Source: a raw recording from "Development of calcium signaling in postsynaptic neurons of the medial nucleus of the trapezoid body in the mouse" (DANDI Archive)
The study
The MNTB is an auditory brainstem relay of glycinergic neurons, each driven by a giant glutamatergic synapse, the calyx of Held. The authors image calcium in slices from mice aged one day to three weeks, spanning hearing onset (about day 12), while giving receptor agonists or trains of electrical stimuli.

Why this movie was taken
It is one of many recordings made to compare calcium signalling across ages and stimuli. Here the slice is from a postnatal day 7 mouse (sex not recorded), stimulated at 100 Hz; the session file also lists 10 and 50 Hz movies. Left: widefield GCaMP fluorescence (brighter when calcium rises), not corrected for bleaching. Right: dF/F against each pixel's running 40 s median, linear trend removed, from -2.6% (black) to +7.7% (white); slow or sustained changes are therefore suppressed. Paired light and dark edges there suggest tissue movement; bands or uniform shifts may be optical. No motion correction. The clip runs 0 to 192.3 s in 97 frames, about 2 s apart; every second raw frame from 31 to 223 of 240 is shown, pixels binned 4x4, so brief events may be missed. Stimulus times and scale are not recorded. The movie was not chosen for its content and may be uneventful.

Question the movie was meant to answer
Does calcium change in MNTB cells at this age during a recording with 100 Hz stimulation, and if so where, when and for how long?

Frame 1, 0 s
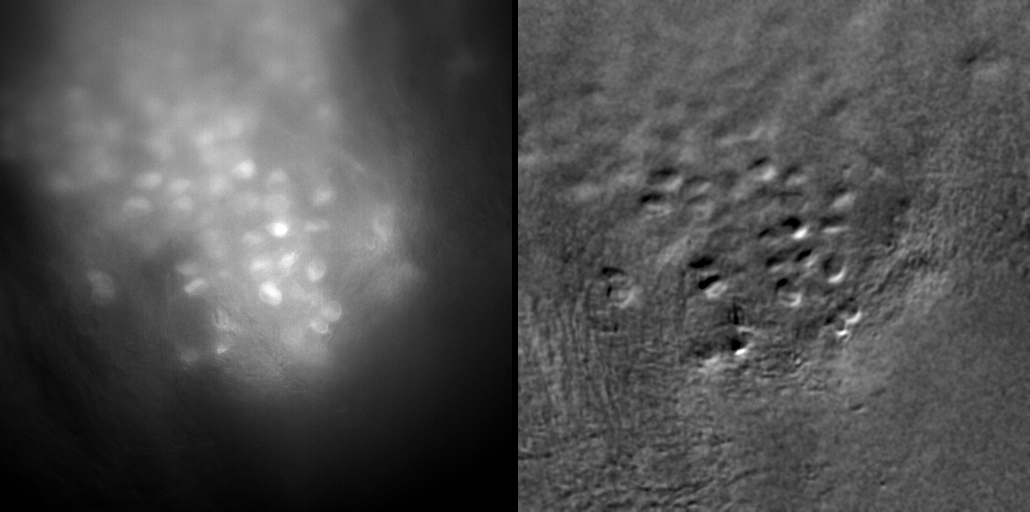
The MNTB's principal neurons, glycinergic cells that turn excitation from the opposite ear into inhibition for neighbouring auditory nuclei, are the bright, rounded cell bodies clustered in this slice. Each normally receives one dominant calyx of Held, whose glutamate release drives AMPA and NMDA receptors. Other work shows that calcium can then enter through NMDA receptors, some AMPA receptors and voltage-gated channels, with metabotropic receptors able to add release from stores; pumps and exchangers clear it. At day 7, before hearing onset, the calyx is still maturing and NMDA currents are large, so a 100 Hz train could load the soma with calcium if transmission keeps up.

For now the neurons show no convincing calcium transient. Several somata show a bright rim around a dimmer centre, as expected when GCaMP stays out of the nucleus. A few glow throughout, which could mean high expression, high resting calcium or poor health; brightness alone cannot tell. In dF/F, nearly every sharp soma has a dark edge on one side and a light edge on the opposite side, all in the same direction, so the tissue is probably displaced from its median position rather than the cells firing. A real response should brighten whole somata.

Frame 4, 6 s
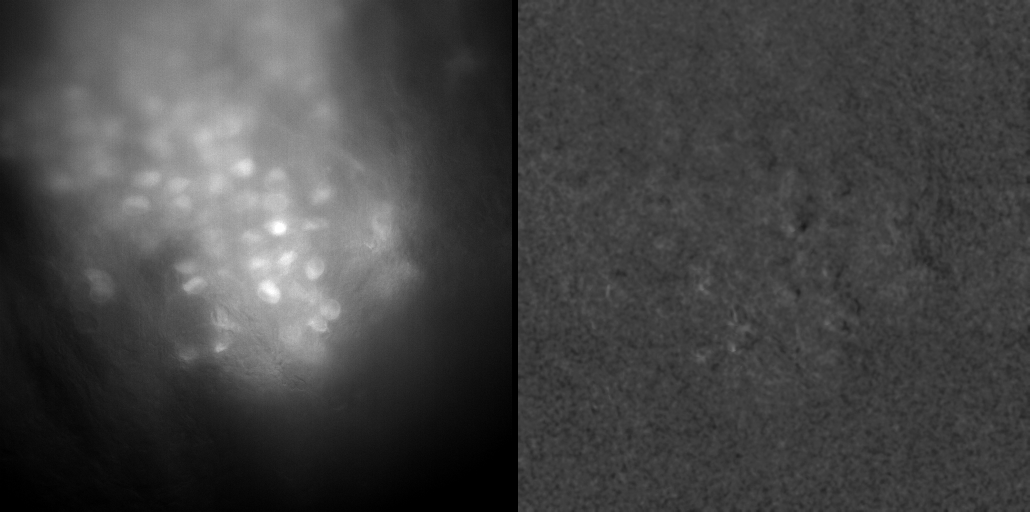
The MNTB neurons remain quiet, and what changed was the slice's position. The opposed dark and light soma edges persist at 2 s but have almost vanished by 4 s, as the cells shift together by a fraction of a soma and then stay put. This supports the earlier reading of displacement: calcium falling in active neurons would dim whole somata, and to different degrees in different cells. The small paired specks left on a few cells probably reflect residual movement. The dF/F band at 4 s and the overall darkening by 6 s also cover areas without labelled somata, so they are probably optical.

Quiet is plausible here. Before hearing onset, other work shows that the cochlea drives spontaneous bursts through this pathway, but a brainstem slice has lost that input, so calyces probably release little glutamate unless stimulated. Resting pumps and exchangers can then hold calcium steady. Nothing here shows that the 100 Hz train has begun, though a brief transient could fall between frames.

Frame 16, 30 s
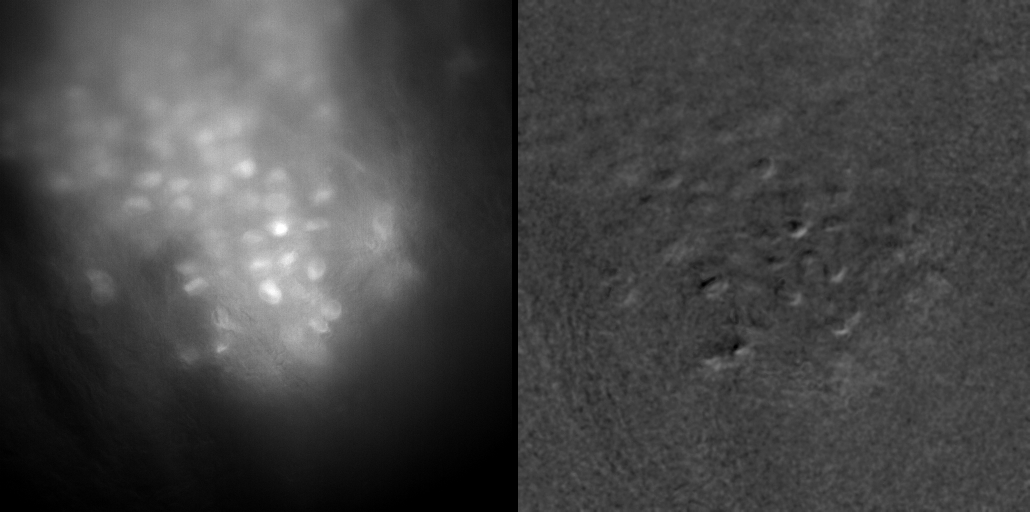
The MNTB neurons hold a steady calcium baseline through most of this interval. In the sampled frames from 14 to 26 s, the labelled somata are almost indistinguishable from surrounding tissue in dF/F, so there is no sign of spontaneous bursting or of a lasting response to a train. Calcium entry and clearance are probably balanced, as expected where calyces release little glutamate between stimuli, although a slow drift would be suppressed in this measure. Weak paired edges at 10 s belong to a small sideways offset that the slice kept from the earlier shift and lost by about 16 s.

By 30 s the slice moves again. Many somata gain a dark edge on one side and a light crescent on the other, and the sharp cell bodies shift slightly in the direction of the light edges. Synaptic calcium entry should instead brighten somata throughout their GCaMP-filled cytoplasm. Bath flow, or mechanical disturbance from the electrode, could cause the shift, but it cannot be used to time the 100 Hz train. A small response could be hidden beneath it.

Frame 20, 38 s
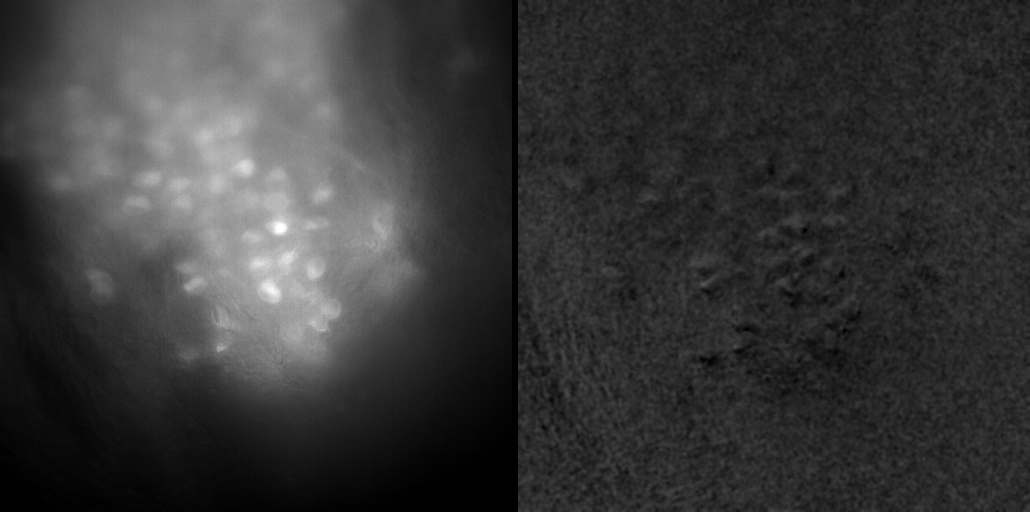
The MNTB neurons still show no calcium rise that can be separated from movement. The slice, rather than the synapse, accounts for most of this change. At 32 s the paired edges are rotated relative to 30 s, and fibrous tissue below the main soma cluster shows the same fine relief. By 36 to 38 s the edges are weaker and many have reversed along one axis, so the tissue has probably swung past its median position and not simply relaxed back. Calcium entry driven by the calyx has no reason to reverse sides within a soma.

A few upper somata carry faint light patches from 34 to 38 s, but most border a dark patch, so I would not call them responses. The overall dimming by 38 s reaches areas without labelled cells and is probably optical, not calcium clearance. If the 100 Hz train has started, any calcium load it left in these sampled frames is too small or too brief to separate from the motion.

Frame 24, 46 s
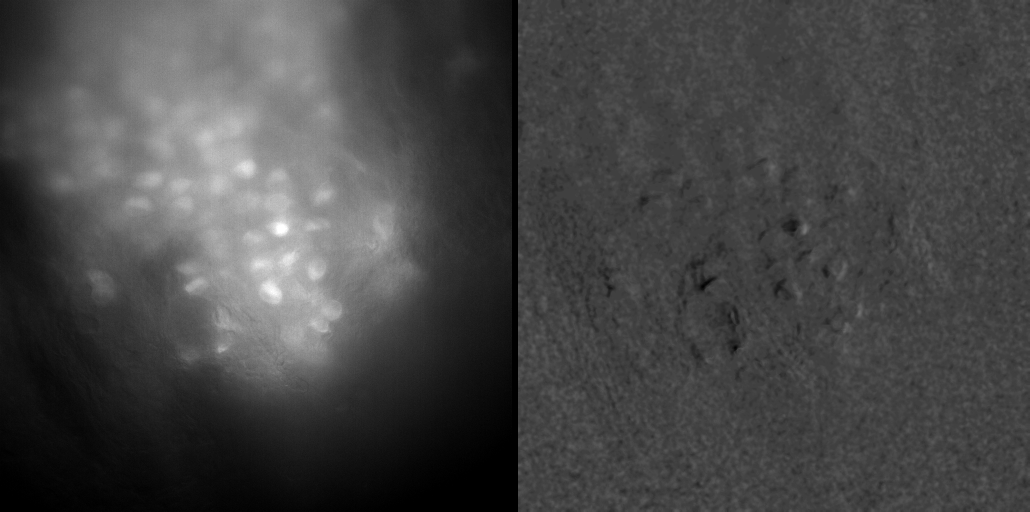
The MNTB neurons still give no separable calcium response, as the slice lurches again. Edges left over at 38 s sharpen at 40 s, then turn abruptly by 42 s, when most sharp somata are dark on one flank and light on the other. That pattern holds at 44 s and fades by 46 s. Fibrous tissue beside the nucleus changes too, darker on one side and lighter on the other, as expected if the whole labelled region slid sideways. Calyx-driven calcium entry would not shift unlabelled fibres along with the cells.

The brightest soma has a broad dark patch beside a small light one, and a few cells at the lower margin are mostly dark. Slight tilt or defocus is a likelier cause than calcium extrusion, since no rise came before it in the sampled frames. The general lightening by 42 s extends beyond the labelled cells, so it is probably optical rather than a response to the 100 Hz train.

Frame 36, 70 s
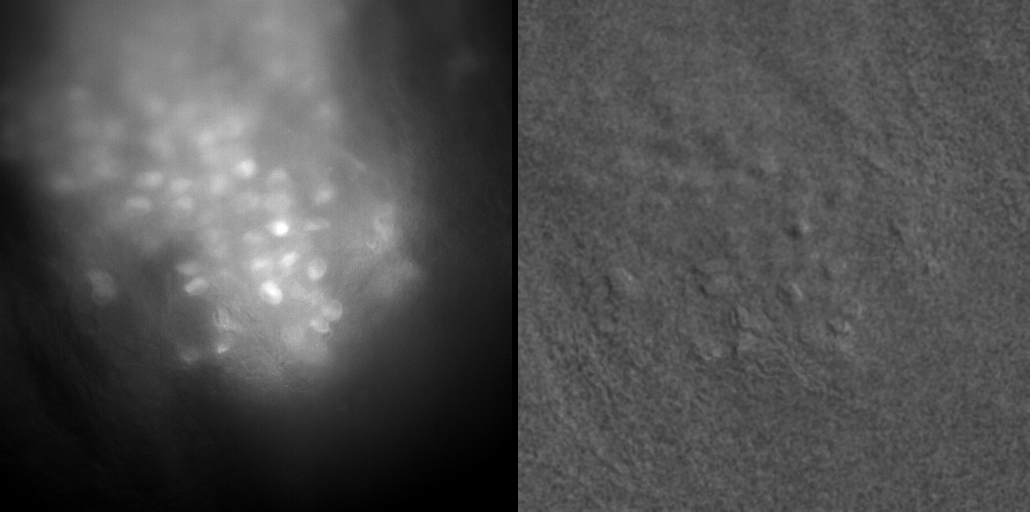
The MNTB neurons settle back to a steady calcium baseline, then the slice begins to drift again. Dark edges still flank many somata at 50 s, only a few remain at 54 s, and by 58 s the labelled cells can hardly be told from surrounding tissue. This is the clearest view of them since 14 to 26 s. The somata show no residual calcium load after the earlier lurches, which strengthens the case that those signals were mechanical. The darker band at 62 s crosses cells and unlabelled tissue alike, so it is probably optical.

From 66 to 70 s soft relief returns. The brightest soma is now dark on the flank opposite to the one that was dark at 50 s, and fibres on both sides of the nucleus join in, as slow displacement predicts. Blurred patches over the deeper cells mix light and dark, so drift or slight refocusing explains them better than calyx-driven calcium entry. No response to the 100 Hz train is identifiable, although one lasting under 2 s could be missed.

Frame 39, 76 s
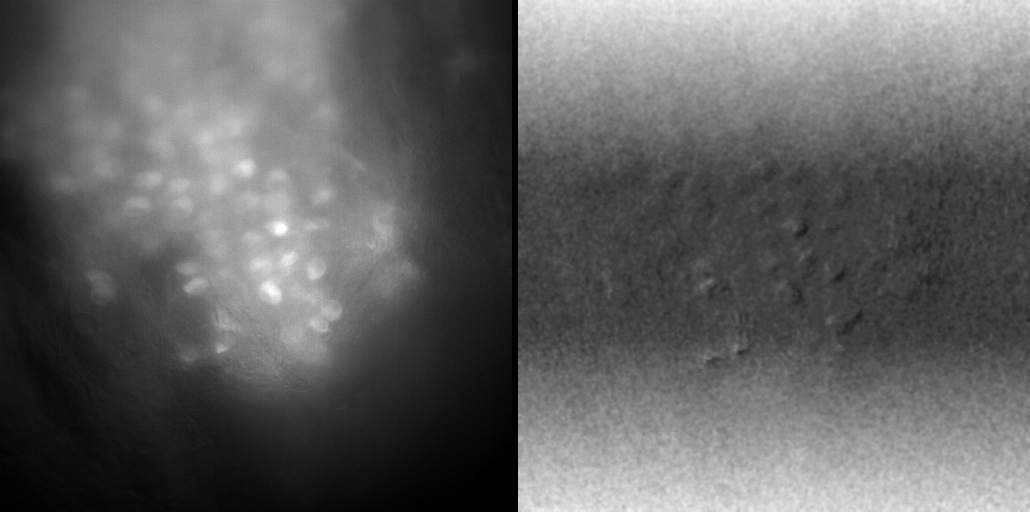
The MNTB neurons still show no calcium rise, even though dF/F changes more sharply at 76 s than at any earlier point. The labelled somata lie mostly in the middle zone, which stays near baseline or slightly dark, while the strong brightening fills the tissue above and below it, including regions without labelled cells. Calcium entering through calyx-driven receptors should follow individual somata. Straight-edged brightening is probably optical, perhaps a light change during a row-by-row camera exposure, and does not show that the 100 Hz train has begun.

The slice itself moves back and then past its median position. The somatic edges seen at 70 s fade by 72 s and are nearly gone at 74 s, with no calcium load left behind. By 76 s several sharp somata, including the brightest, are dark on the flank that was light at 70 s. That reversal again fits displacement. A small somatic response at 76 s could be masked by the optical change.

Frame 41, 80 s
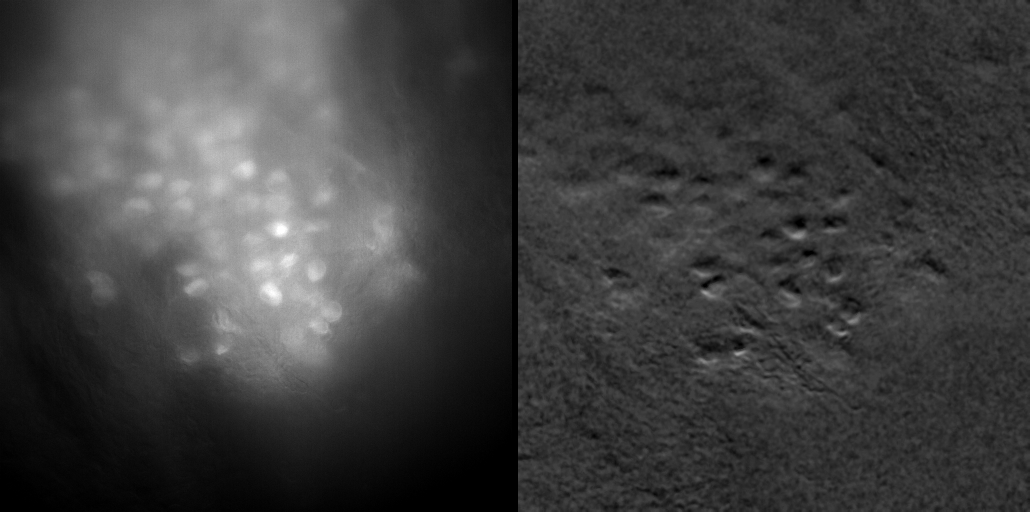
The MNTB neurons stay at a steady calcium baseline, and 78 s tests this better than 76 s did. The sharp somata in the middle zone fade almost completely into their surroundings, as the slice passes close to its median position. This eases my earlier concern that the optical change was hiding a response, at least for these cells; the blurred deeper cells and those at the lower margin still lie within or near the brightening. That brightening has gone by 80 s and left no somatic calcium signal behind, which fits a lighting or exposure change better than synaptic calcium entry.

By 80 s the slice has lurched again. Nearly every sharp soma is light on the side facing the fibrous tissue below the cluster and dark on the opposite side, and the fibres show matching relief. Calyx-driven calcium entry would not produce such uniform polarity. Broader dark patches on a few lower cells probably reflect slight tilt or defocus. No response to the 100 Hz train can be identified.

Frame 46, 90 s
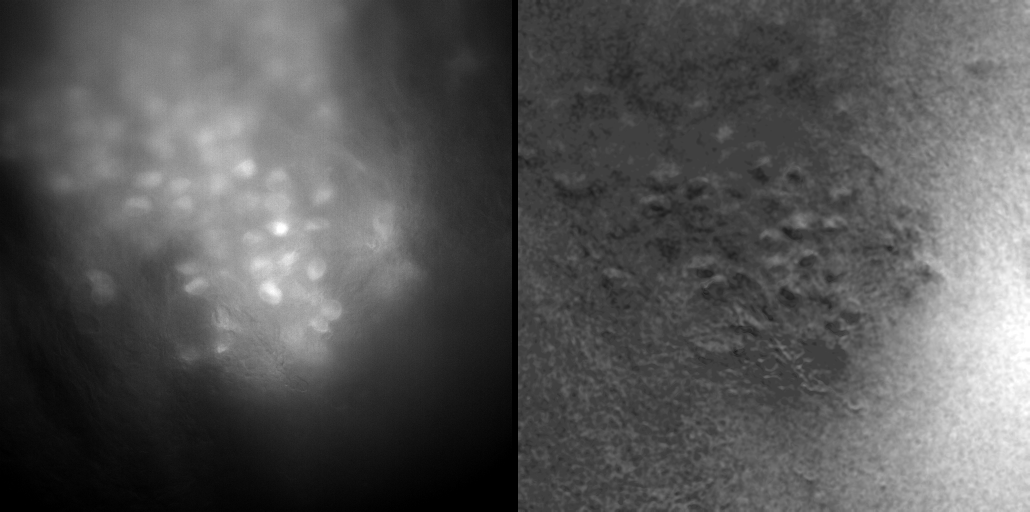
A few MNTB neurons may be starting to take up calcium at 90 s. Once the slice's movement is allowed for, one blurred soma above the sharp cluster and a blurred patch between two sharp somata are each about 1% brighter than their surroundings than they were at 82 to 88 s. The other labelled somata show no separable rise, so at most a few inputs are active, and signals this small stay tentative.

The much larger dF/F change at 90 s lies in dim tissue beside the nucleus, with few or no recognisable labelled somata. It fades smoothly toward the cell cluster and is absent at 88 s. Calcium in unlabelled-looking neuropil or glia cannot be strictly excluded, but stray light from one side is likelier, because a little added light gives a large dF/F where resting fluorescence is low. It does not by itself time the 100 Hz train.

The slice meanwhile swings through its median position. Somatic edges weaken from 82 to 84 s, turn sideways and nearly vanish by 86 s, then reverse at 88 s and strengthen at 90 s. The brightest soma is now light on the flank that was dark at 80 s, as displacement predicts.

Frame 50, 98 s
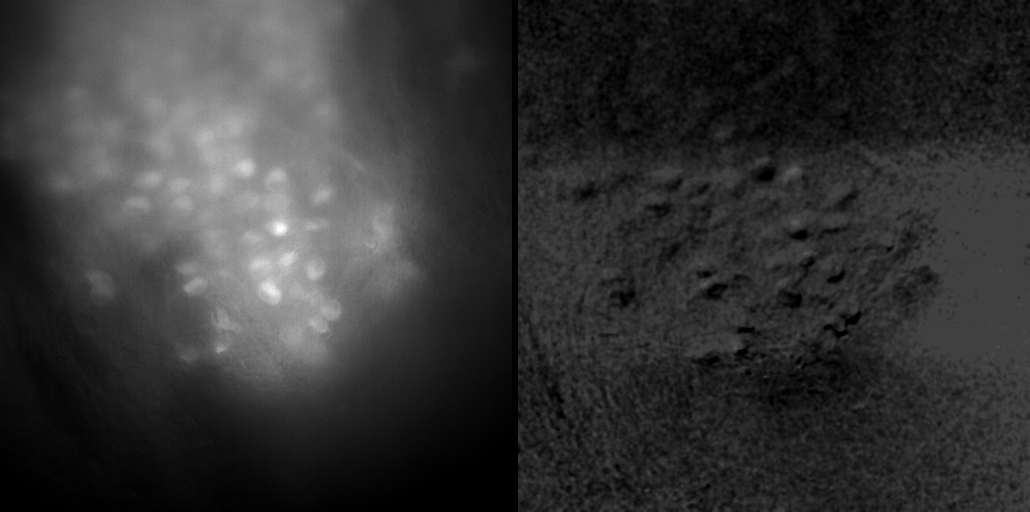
A group of MNTB neurons now takes up calcium together, probably in response to the 100 Hz train. At 92 s several blurred, deeper somata above the sharp cluster lighten in dF/F, along with a sharper soma at the cluster's upper edge, whose rim brightens around a dimmer centre as cytoplasmic GCaMP should. By 94 s they and the tissue between them brighten strongly. Once movement is allowed for, the deeper somata gain about 1 to 2.5% over their surroundings and the sharper one nearly 5%, while most lower cells show only motion relief. Stray light should not pick out somata, and the sharp cells do not lose the absolute contrast expected if the focus had moved to deeper ones. Similar patchy brightening appears between 92 and 102 s in three other stimulated slices of this dataset, two of the same age, which suggests a stimulus at a set point in the recording.

The train probably recruited only some calyx axons, with calcium entering through glutamate receptors and voltage-gated channels; the glow could be neurites or scattered light. The deeper somata lose most of their rise by 96 to 98 s, as pumps and exchangers would allow after brief entry. The sharper soma does not: it is still about 4% above its surroundings at 98 s, and the patch between sharp somata also stays lighter. Their calcium load is outlasting the event.

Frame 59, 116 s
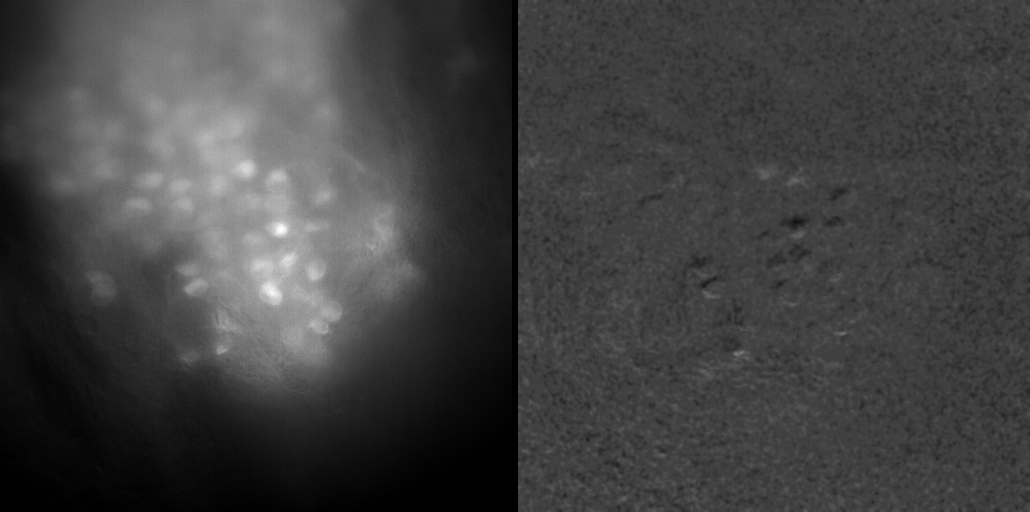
One MNTB neuron still carries the calcium load it gained at 92 to 94 s, while most responders have recovered. The soma at the upper edge of the sharp cluster stays about 3.5 to 5% brighter than its surroundings from 100 to 116 s, once movement is allowed for, and the blurred patch between sharp somata stays about 1.5% up. In dF/F this shows only as a light patch that becomes hard to tell from motion relief, since the running median absorbs a lasting rise. A load this long needs continued entry, release from stores or poor clearance, not slow decay of one brief influx; which of these acts cannot be told. One blurred soma above the cluster keeps a fainter tail to about 104 s. No second group response appears.

The slice creeps by about a pixel to 106 s, turns back to 110 s, then moves on, so relief eases at 104 s, sharpens by 110 s and has reversed in several somata by 116 s. The light crescent on one upper soma at 112 s probably reflects this movement.

The overall darkening lifts by 116 s in cell-free tissue too, so it is probably optical rather than a calcium undershoot.

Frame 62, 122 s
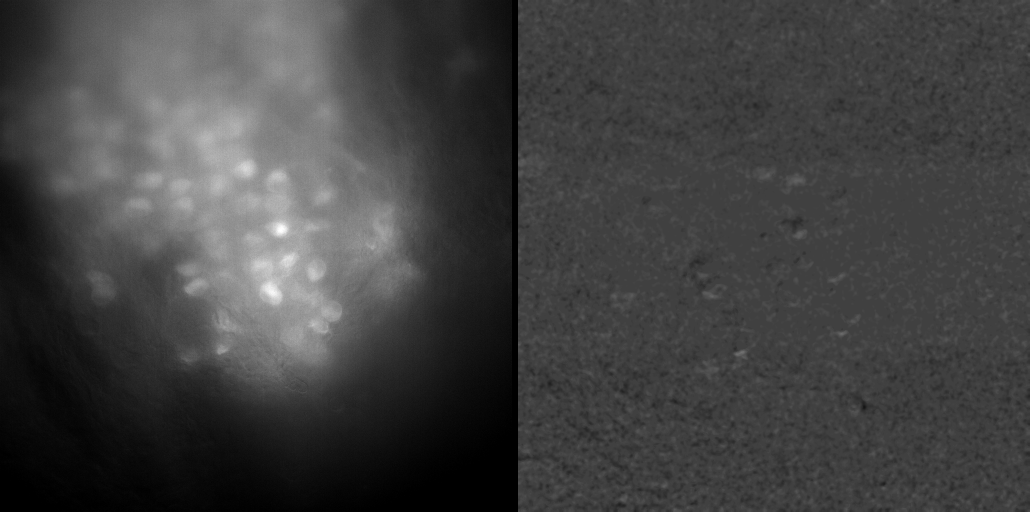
Most MNTB neurons are at their calcium baseline, but the soma at the upper edge of the sharp cluster stays about 4.5% brighter than its surroundings, nearly half a minute after the 92 to 94 s response. The blurred patch between sharp somata also remains up. At 118 and 120 s the tissue above and below the sharp cluster brightens strongly in dF/F, but the rise is smooth, reaches cell-free areas and is gone by 122 s, while the other sharp somata in the middle zone show only motion relief. This closely repeats the 76 to 78 s pattern, which strengthens the case for a lighting or exposure effect over calcium entry driven by a further train.

Where that glow reaches the blurred, deeper cells, it does not pick out individual somata as at 94 s. Extra light therefore does not explain the 94 s response.

The slice shifts little: somatic edges keep their 116 s polarity and fade from 120 to 122 s as the tissue eases back. Few somata keep any signal as the edges fade, so sustained calcium is confined to a small part of the nucleus.

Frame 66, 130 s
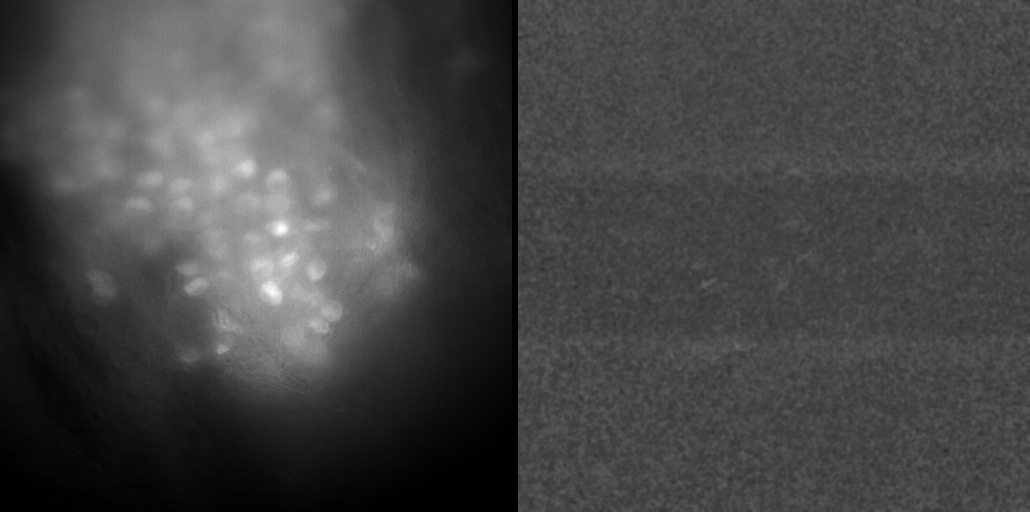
Most MNTB neurons hold a steady calcium baseline, in one of the clearest views of them so far. The remaining somatic edges fade from 122 to 124 s, and by 126 to 128 s the sharp somata in the middle zone can hardly be told from surrounding tissue in dF/F. That flat map hides one exception: the soma at the upper edge of the cluster is still about 4% brighter in the GCaMP image, relative to its neighbours, than before 92 s, and the patch between sharp somata is still slightly up. The running median has adopted both as baseline. Calcium is therefore balanced in most cells and held at a higher level in at least one.

The tissue above and below brightens at 124 and 128 s but not at 126 or 130 s. Such on-off switching across labelled and cell-free tissue alike fits a lighting or exposure effect far better than repeated calyx-driven calcium entry. The deeper cells that brightened at 94 s lie partly under this glow, but show no lasting response in the clearer frames between.

By 130 s a few thin light flecks mark the edges of lower somata. They do not fill the cytoplasm, so slight residual movement is the likelier cause.

